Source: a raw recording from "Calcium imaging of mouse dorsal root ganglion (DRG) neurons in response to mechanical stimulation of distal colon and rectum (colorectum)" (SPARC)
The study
The authors image DRG neurons, ex vivo and still connected to the distal colon and rectum, to characterise how colorectal afferents respond to mechanical and chemical stimuli and where these neurons lie.

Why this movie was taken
It is one of many recordings across ganglia and stimuli, not chosen for its content. It shows the L6 DRG of a female mouse, 21.7 weeks, zymosan group. From the file name, the stimulus is fluid flow along the colorectal lining (mucosal shear); onset times are not recorded. "Lyr2" may mean a focal layer (unsure). VGLUT2 sensory neurons express GCaMP6f (brighter when calcium rises); only a small share serve the colon. Widefield, 175 frames, 0 to 34.8 s, one frame kept in 12, so brief events can be missed. Scale not recorded; the record's pixel size and frame rate don't fit this file. Top: fluorescence, reduced in size. Bottom: same field, aligned and lightly smoothed, each spot's rise over baseline relative to its surroundings (black none, white 4%). It hides field-wide changes; focus shifts, movement or debris can light it up, and rings or crescents are probably dust.

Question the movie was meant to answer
Do any L6 neurons change calcium during mucosal shear, and if so, where and when?

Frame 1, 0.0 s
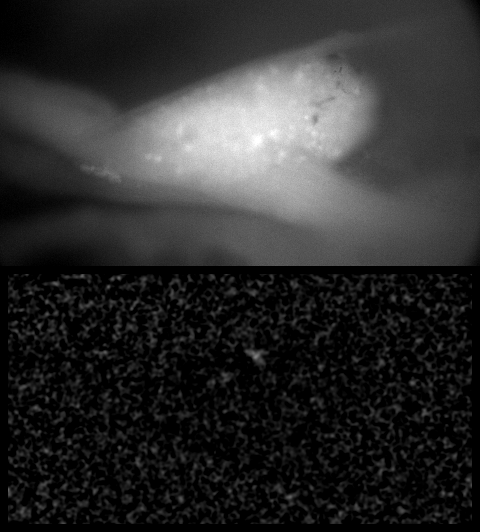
This L6 dorsal root ganglion holds the cell bodies of sensory neurons, each sending one axon branch to the periphery and another to the spinal cord. The somata crowd the broad, bright body of the ganglion, which narrows into paler fibre bundles, probably root and nerve. Many VGLUT2 neurons carry GCaMP6f, so the strong haze is resting signal summed through the depth of tissue, and the brighter spots are probably somata with more indicator or higher resting calcium. Brightness alone does not mark them as active.

Only a few of these cells should innervate the colorectum. When flow shears the mucosa, mechanically sensitive endings, excited directly or through signals from the epithelium, should fire; spikes reaching the soma would open voltage-gated calcium channels and brighten GCaMP6f. Zymosan, a yeast-wall irritant, is known to sensitise colorectal afferents in other work, but one recording cannot test that.

The ganglion looks mostly quiet now: relative change is near noise, apart from one weak, irregular patch within the ganglion near its upper margin, with a fainter hint beside it. This could be a neuron with calcium already raised, or slight movement or defocus. Without a known flow onset, it cannot be tied to shear.

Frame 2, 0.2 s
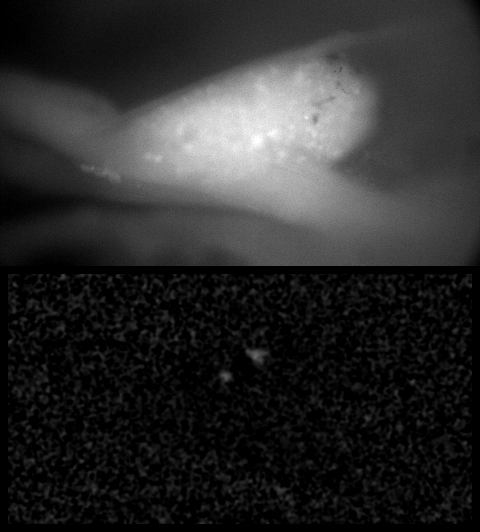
Two small sites in the ganglion now stand out from their surroundings, but only the rounder one looks like a single neuron with calcium slightly above baseline. It was a faint hint deeper in the ganglion body and is now a compact spot, as expected of one soma. The irregular patch nearer the upper margin persists in the same place, so it is unlikely to be one-frame noise, yet a steady signal of this kind need not be calcium.

GCaMP6f can brighten within a fraction of a second after a few spikes open calcium channels, so a real rise in the second cell is plausible. However, the background flicker has also dropped, which could simply reveal a weak signal already present. The patch's ragged outline could mean overlapping somata blurred by tissue, or tissue sitting slightly away from its usual position or focus.

Elsewhere the ganglion shows no distinct local rise. Signal present from the first frame may be ongoing activity rather than a response to shear.

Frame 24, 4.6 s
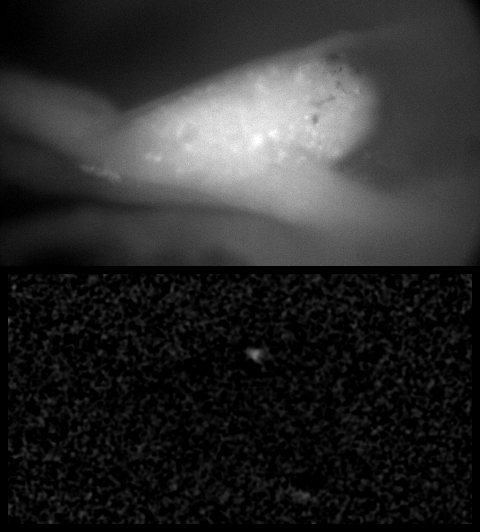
The round, soma-like spot deeper in the ganglion has lost its signal: it is gone by 1.0 s and does not return in the frames shown. A fall within about 0.8 s would suit a short burst of spikes ending, with calcium then pumped out or buffered and GCaMP6f releasing it. Its start is barely captured, so a brief focus change remains possible.

The patch near the upper margin persists, slightly more compact. If it is neuronal, repeated firing or slow calcium clearance is probably holding calcium up. A steady focus offset would look similar, and nothing here marks a response to flow.

From about 1.6 s a faint, elongated streak flickers along the lower edge of the pale fibre bundle, outside the cell-rich ganglion. With a dark area beside it in the latest frame, it is more likely slight tissue movement than a responding soma. No other neuron rises clearly above the noise.

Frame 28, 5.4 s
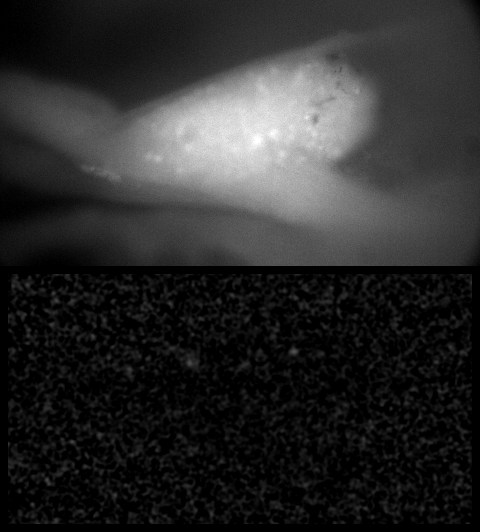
The ganglion and its nerve are jolted at about 5.0 s, probably as flow starts, and sites inside the ganglion begin to brighten within about 0.4 s. The whole field steps very slightly in position, the haze outside the ganglion dims by about 1%, and the streak along the fibre bundle, where no somata are expected, is gone by 5.0 s. In a distension recording of this same ganglion, similar steps come in four bouts of roughly 5 s, matching the usual pressure pulses (PMC6513768). Flow onset is therefore a reasonable guess here, but nothing marks it directly.

The patch near the upper margin fades with the jolt: strong at 4.8 s, weaker at 5.0 s, faint at 5.2 s and nearly gone by 5.4 s. As it goes, a faint site emerges just beside it, deeper in the ganglion. This exchange fits tissue moving better than one neuron falling silent as its neighbour fires, so the patch probably reported position rather than calcium held up by spiking.

Two other sites appear by 5.2 to 5.4 s, one diffuse and toward the narrow end, one small and compact toward the broad end. The compact one, nearly 2% above baseline, could be a soma whose peripheral ending was excited by the flow. Because both rise during the jolt, they need to persist before counting as activity.

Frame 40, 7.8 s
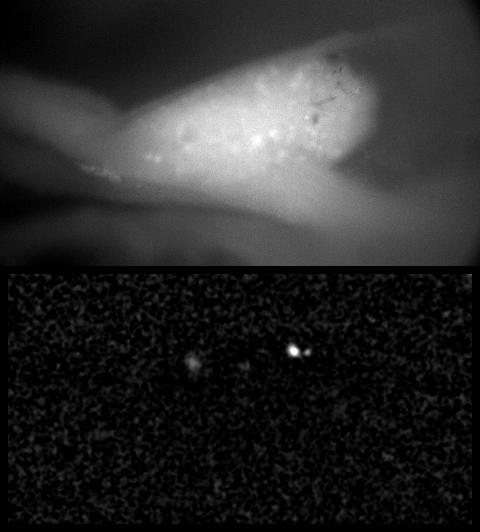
A neuron in the broad half of the ganglion is now loading with calcium, the clearest sign of activity so far. Its compact site first rose just after the jolt at 5.0 s, dimmed slightly by 5.8 s without being lost, then climbed steeply from 6.2 to 7.0 s and stays bright, about 8% above baseline. A climb lasting about a second suits a train of spikes, each admitting calcium faster than the soma clears it. The round, fixed shape and the size of the rise argue against movement, since the tissue shift had already finished. In other recordings of this ganglion the same spot also brightens after similar jolts during flow, and in one it brightens with every distension step, so this is probably a mechanically sensitive colorectal afferent.

A smaller spot appears right beside it at 7.6 to 7.8 s, possibly an adjacent soma joining later, but it must persist. The diffuse site toward the narrow end strengthens by 6.2 s and then holds, perhaps a deeper, scatter-blurred neuron with modestly raised calcium. The weak site that replaced the upper-margin patch also holds, as displaced tissue would. Staggered onsets of the neurons could reflect different thresholds or receptive fields along the flow.

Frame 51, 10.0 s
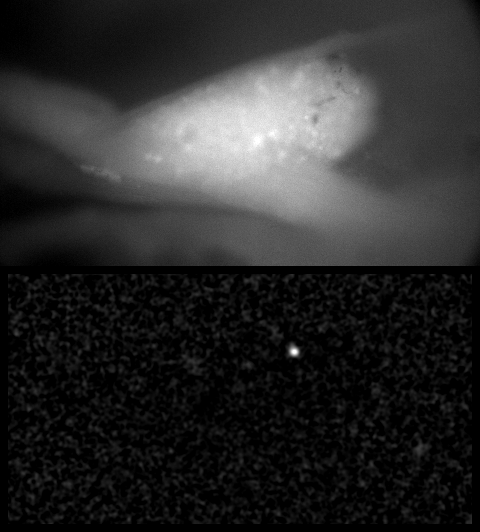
The neuron in the broad half of the ganglion keeps its calcium high while the small site beside it and the diffuse site return toward baseline. It stays bright and fixed through 10.0 s, still about 7% above baseline some three seconds after its climb. Continued spiking is the likelier cause, because GCaMP6f in mouse DRG somata usually returns to baseline within 1 to 2 s of a spike in other work (PMC6513768). Slow clearance alone should have shown a clear fall by now.

The small site beside it looks like a brief transient: it peaks near 8.0 s, fades by 8.8 s and is gone by 9.2 s. Because it falls while the main cell stays bright, it is not simply light scattered from that cell, and is probably a separate soma that fired briefly. The diffuse site toward the narrow end fades more gradually, almost lost by 9.6 s. These overlapping declines could reflect adaptation or a weakening stimulus, though a slight focus shift could explain the diffuse one.

A faint patch flickers beyond the ganglion, where somata are not expected, so it is probably not neuronal.

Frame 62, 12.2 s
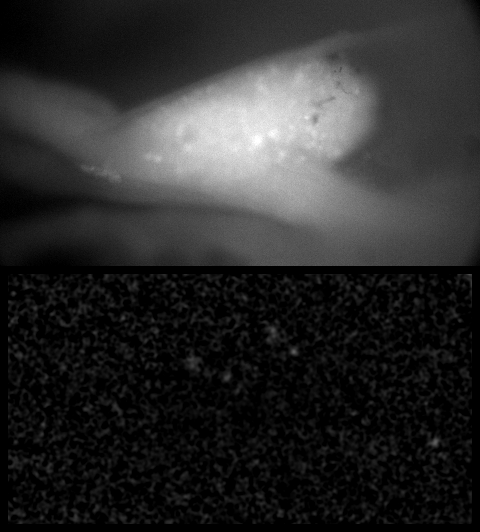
The bright neuron in the broad half of the ganglion is now clearing its calcium. Its signal falls steadily from 10.0 s, is clearly dimmer by 11.4 s and is only just above background at 12.2 s. The spot stays round and fixed as it dims, which fits a soma recovering better than tissue shifting. GCaMP6f itself usually releases calcium within a few hundred milliseconds in other work, so a decline over about two seconds probably reflects pumps and organelle uptake, with spiking stopped or tapering off. Whether flow ended or the ending adapted cannot be told.

The diffuse site toward the narrow end returns at 10.4 s and persists weakly, so its earlier decline was not lasting. Faint sites also appear near the upper margin and deeper in the ganglion by 11.8 to 12.2 s; these could be weakly active somata or a slight focus change.

The patch beyond the ganglion drifts gradually outward, supporting a floating particle rather than a neuron.

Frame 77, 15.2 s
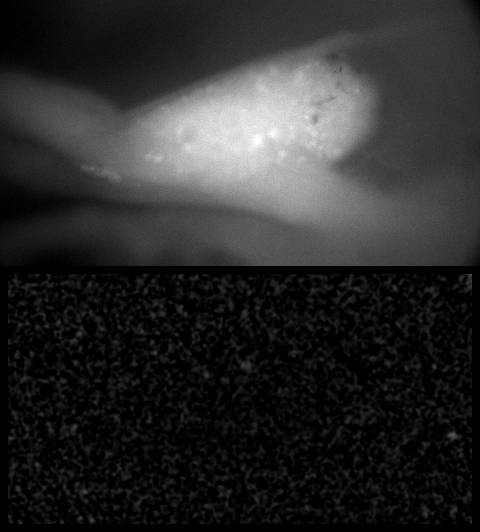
The ganglion is returning toward a quieter state, with only small, scattered rises after the strong response. The neuron in the broad half, nearly back to baseline at 13 s, brightens weakly again at 13.8 to 14.4 s in the same place, then fades by 15.0 s. A few extra spikes could cause this while recovery was nearly complete.

Around 13.2 s the diffuse site toward the narrow end fades. It had risen with the jolt at about 5 s but now declines although the tissue shows no new step in position, so adaptation of a deeper neuron fits better than movement. A small site toward the narrow end rises at the same time, peaks at about 14.0 s and is faint by 15.0 s, probably a short burst in another soma. Its larger neighbour, the weak site that replaced the upper-margin patch, is not new; it strengthens a little near 13.6 s and stays raised. A spot near the lower margin, beside the pale fibre bundle, flickers at 14.4 s, too weakly to count alone.

None rivals the earlier response. The decline could reflect adaptation or weaker flow, since no marker shows whether flow continues.

The patch beyond the ganglion keeps moving outward, further supporting a particle.

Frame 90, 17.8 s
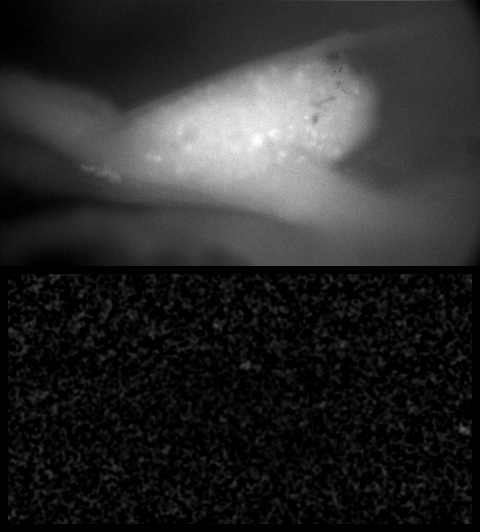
Two neurons in the broad half of the ganglion brighten briefly, one after the other, each probably firing a few spikes. The first is the earlier strong responder, now in another small bout: its site rises from 15.4 s, is clear at 15.6 to 15.8 s, dimmer by 16.2 s, and leaves a faint tail to about 17.4 s. The second, near the lower margin beside the pale fibre bundle, is absent at 16.0 s, strongest at 16.6 s, when it is nearly 4% above baseline, and nearly gone by 17.4 s. It flickered in the same place at 14.4 s, which supports a real soma there. A rapid rise followed by a fall over about a second fits a short burst with quick calcium clearance.

The strong responder has therefore shifted from one long calcium load to brief, separate bouts. That would suit an afferent adapting to a maintained stimulus, though weaker or intermittent flow could do the same. The separate timing of the two cells, with no streak along the bundle, makes a shared tissue shift unlikely.

The weak site beside the old upper-margin patch holds through 17.8 s, as expected while the tissue stays displaced. The probable particle continues outward beyond the ganglion.

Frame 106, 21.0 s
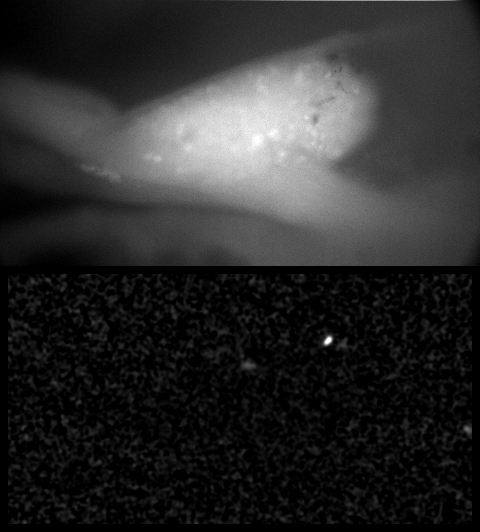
A small, compact site near the upper margin of the ganglion's broad end is now the strongest local signal, probably a neuron firing in separate bursts. It is absent at 18.4 s, faint at 18.8 s and bright by 19.4 to 20.0 s, then drops part of the way by 20.4 s and is bright again at 21.0 s, more than 8% above baseline. Each burst would let calcium in through voltage-gated channels, with partial clearance in the pause between.

A partial drop within 0.4 s is quick but plausible, since GCaMP6f in mouse DRG somata can resolve single spikes at up to 4 Hz (PMC6513768). The site lies near dark specks on the ganglion, but the specks show no shift that matches its rise and fall, so debris uncovering brighter tissue is unlikely. The weak deep site holds steadily throughout, which also argues against a change in focus.

A faint spot beside the bright one at 21.0 s needs to persist. The neuron starts many seconds after the probable flow onset, so it could be a late, high-threshold or spontaneously active cell.

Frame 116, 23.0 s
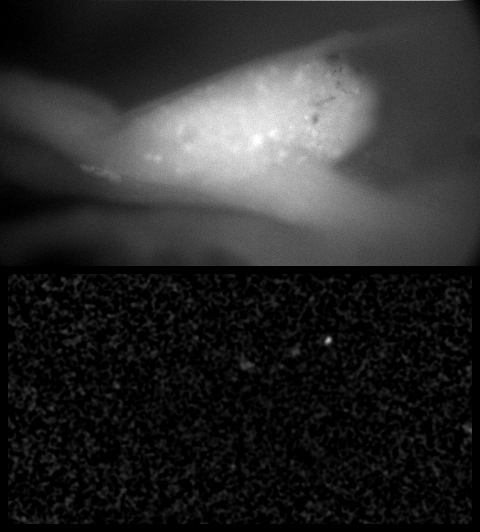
The neuron near the ganglion's upper margin keeps its calcium high for about another 1.6 s and then recovers. It reaches about 10% above baseline near 21.8 s, declines from about 22.2 s and is clearly dimmer by 23.0 s. A second, larger load after the brief dip suits renewed firing, with pumps and buffers lowering calcium once spiking slows.

The earlier strong responder in the broad half fires again, after being quiet since about 18 s. Its site, between the upper-margin cell and the deep one, emerges at 21.8 s, is strongest around 22.2 to 22.4 s and has fallen by about half at 23.0 s. Its rise is smaller than its first load, so it probably fired fewer spikes. The two cells dim together at the end. A common drive weakening could contribute, but their onsets are about three seconds apart and the weak deep site barely changes, so separate bursts that happen to overlap are just as likely.

The faint spot beside the bright cell at 21.0 s was gone by 21.4 s, so it does not count as activity.

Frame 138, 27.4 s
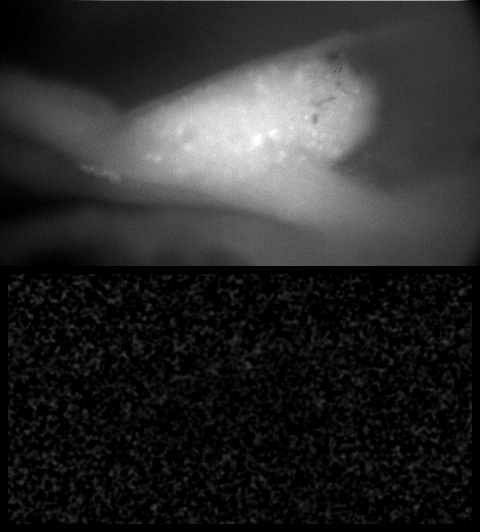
The ganglion returns to quiet after two last small responses from different neurons, and no site stands clearly above noise at 27.4 s. The upper-margin neuron completes its recovery: its signal is almost gone by 23.8 s, consistent with spiking having stopped and calcium being pumped out.

The earlier strong responder brightens once more, strongest at 23.8 s and lost by 24.4 s, probably another short burst. It rises while its upper-margin neighbour is falling, so a shared loss of drive or focus does not explain both. Another compact site, in the broad half beside the dark specks, appears by 24.0 s, is strongest at about 24.8 s and has gone by 26.4 s. The same place brightens for several seconds in a distension recording of this ganglion, which favours a neuron over debris.

The weak deep site holds through 26.6 s, then dims to a trace by 27.4 s, and the haze around the ganglion brightens slightly at about 27.2 s. Since that site arrived with the jolt at about 5.0 s, its fading may mean the tissue is settling back and flow is ending. That timing is a guess, because no marker reports flow.

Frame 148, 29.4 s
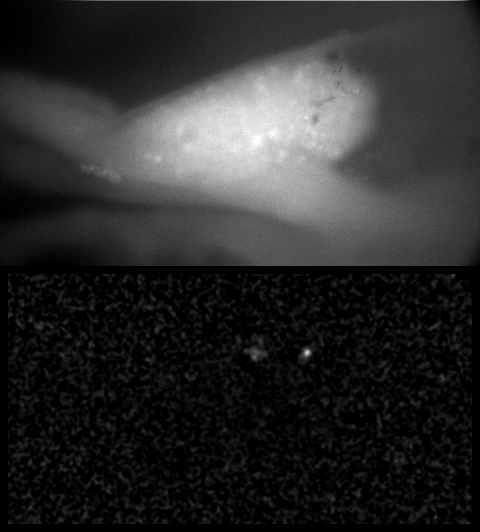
The small neighbour of the earlier strong responder is starting a new calcium response. Its compact site is absent at 28.4 s, a trace at 28.8 s, faint at 29.0 s and bright by 29.4 s. It occupies the same place as the spot that fired briefly at 7.6 to 8.8 s, while the strong responder beside it stays silent. A rise this quick suits a burst of spikes opening calcium channels faster than the soma can clear the load.

The irregular patch of the opening seconds returns in the same place by 27.8 s and holds through 29.4 s, just as the weak deep site beside it disappears. This reverses the exchange seen at about 5 s, so the tissue has probably returned to its starting position, perhaps because flow has stopped. The patch is therefore better read as position than as somata with raised calcium.

A smaller spot on its narrow-end side shows at 27.6 to 28.0 s and is gone by 28.4 s, possibly a short burst in another soma. If flow did end near 27 s, the new rise would follow the stimulus. It could then be an off-response or spontaneous firing.

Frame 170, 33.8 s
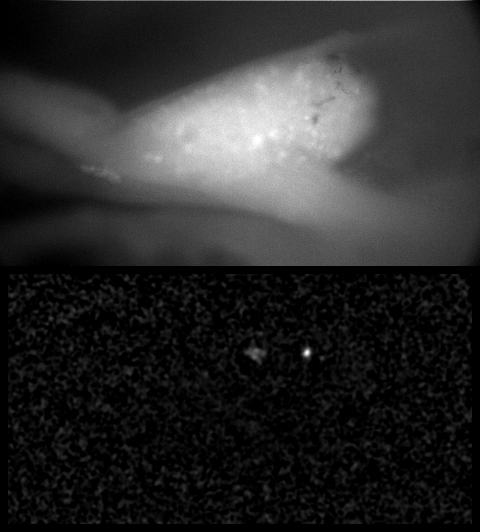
The neuron in the broad half of the ganglion fires in at least two probable bursts, the second giving the more sustained rise. Its site, bright at 29.4 s, dims by 30.2 s and is faint at 30.6 to 30.8 s. It then recovers in the same place by 31.2 s, is strong by 32.4 s and stays bright through 33.8 s, more than 6% above baseline. Pumps and buffers probably cleared most of the first calcium load before renewed spiking reopened calcium channels. Continued firing probably now holds calcium up, since a single burst should clear within a second or two.

A much weaker spot appears on its broad-end side at 32.4 s and persists. The same place is a strong, separate responder in another shear recording of this ganglion, so it could well be a neighbouring soma, although it is weak here and rises with the main cell.

The irregular patch toward the middle barely changes while this cell falls and recovers. The tissue is therefore holding its position, and the bursts are not a movement effect. They come after the probable end of flow, so spontaneous firing or an off-response is at least as likely as a response to shear.

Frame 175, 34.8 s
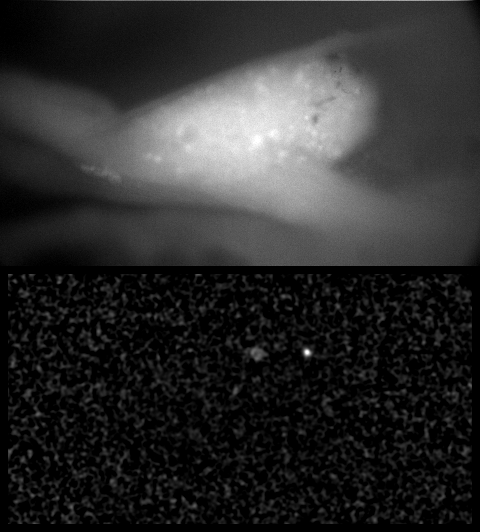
The neuron in the broad half of the ganglion still holds its calcium high when the recording ends, so its recovery is not captured. Its compact site stays bright and fixed from 33.8 to 34.8 s, about 6% above baseline and with no clear decline. More than two seconds after it became strong, this suits continued firing better than slow clearance. The much weaker spot beside it is lost by about 34.2 s while the main cell stays bright. A single local shift lighting both is therefore less likely, but the spot was too faint to count firmly as a second neuron.

The irregular patch toward the middle persists, as expected if the tissue has not moved again. It looks rounder at 34.8 s, but background noise jumps in that last frame, so the change in outline is not evidence of new activity.

Overall, a few L6 neurons probably changed calcium at separate times, some repeatedly. The earlier strong responder began just after the jolt near 5 s and is the best candidate for a shear response. This last neuron became strong only after the tissue settled back near 27 s, so its link to shear is weak.

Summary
The ganglion holds sensory somata; spikes arriving from peripheral endings should open calcium channels and brighten GCaMP6f. Against a largely steady field, a few compact sites rose by about 2 to 10%, probably individual neurons. At about 5.0 s the tissue stepped slightly and the surrounding haze dimmed by about 1%, probably as flow began. The clearest neuron, in the broad half, began to rise at 5.2 to 5.4 s, climbed from 6.2 to 7.0 s to about 8%, stayed high to 10.0 s, and had cleared most of its calcium by 12.2 s. The same cell then fired smaller bouts near 14.2, 15.6, 22.4 and 23.8 s. A smaller neighbour rose at 7.6 to 8.8 s and again from 29.0 s to the end. A cell near the lower margin peaked at 16.6 s, an upper-margin cell was active from 18.8 to 23.6 s, and one beside the specks from 24.0 to 26.2 s. The ganglion was quiet at 27.4 s.

The patch near the upper margin, present to 5.2 s and again from 27.8 s, exchanges with a deeper weak site that is raised only in between. Both probably report tissue position, not calcium.

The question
Largely answered for whether, where and when; only probably for cause. Some L6 neurons very probably changed calcium. The best evidence is two compact, adjacent sites in the broad half (see 7.8 and 34.8 s; both silent at 4.8 and 27.4 s), and the upper-margin cell (see 21.8 s). Flow onset is not marked, but in a distension recording of this ganglion the same field steps and patch exchange come in four bouts of roughly 5 s, as pressure pulses would. Flow therefore probably ran from about 5 to 27 s here. The strong responder begins within about 0.4 s of the first step. Its place also brightens after similar steps in two other shear recordings, though once briefly before the step, and in four bouts with the steps of one distension recording. It is thus probably a colorectal afferent driven by flow; cells that answer both stimuli are called muscular-mucosal in other work (PMC6513768). The neighbour's late firing follows the probable flow, and the upper-margin cell fires at unrelated times in other recordings, so neither is securely shear-driven. Brief or field-wide responses could be missed.

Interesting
1. The strong responder changes from one long load to brief bouts while the tissue still seems displaced. This could be adaptation to maintained flow or weakening flow; I am fairly sure it is one cell, less sure of the cause. Recording flow pressure alongside repeated timed flow would separate them.

2. The adjacent neurons overlap briefly near 8 s, but only the smaller one is strong at the end, after the probable end of flow. It also rises late, after the last step, in a distension recording. It could be spontaneously active or give an off-response; coupling through satellite glia is a guess. Long recordings without stimulation, retrograde colonic tracing and a gap-junction blocker would help.

3. The two strong broad-half cells are not among the brightest resting somata, most of which change by about 1% or less; the upper-margin cell is moderately bright at rest. The quiet bright cells may serve other targets, hold more indicator or be injured, and high baseline can shrink relative change. The mismatch is moderately sure, its cause unknown. Nerve stimulation followed by high potassium would test whether they can respond.

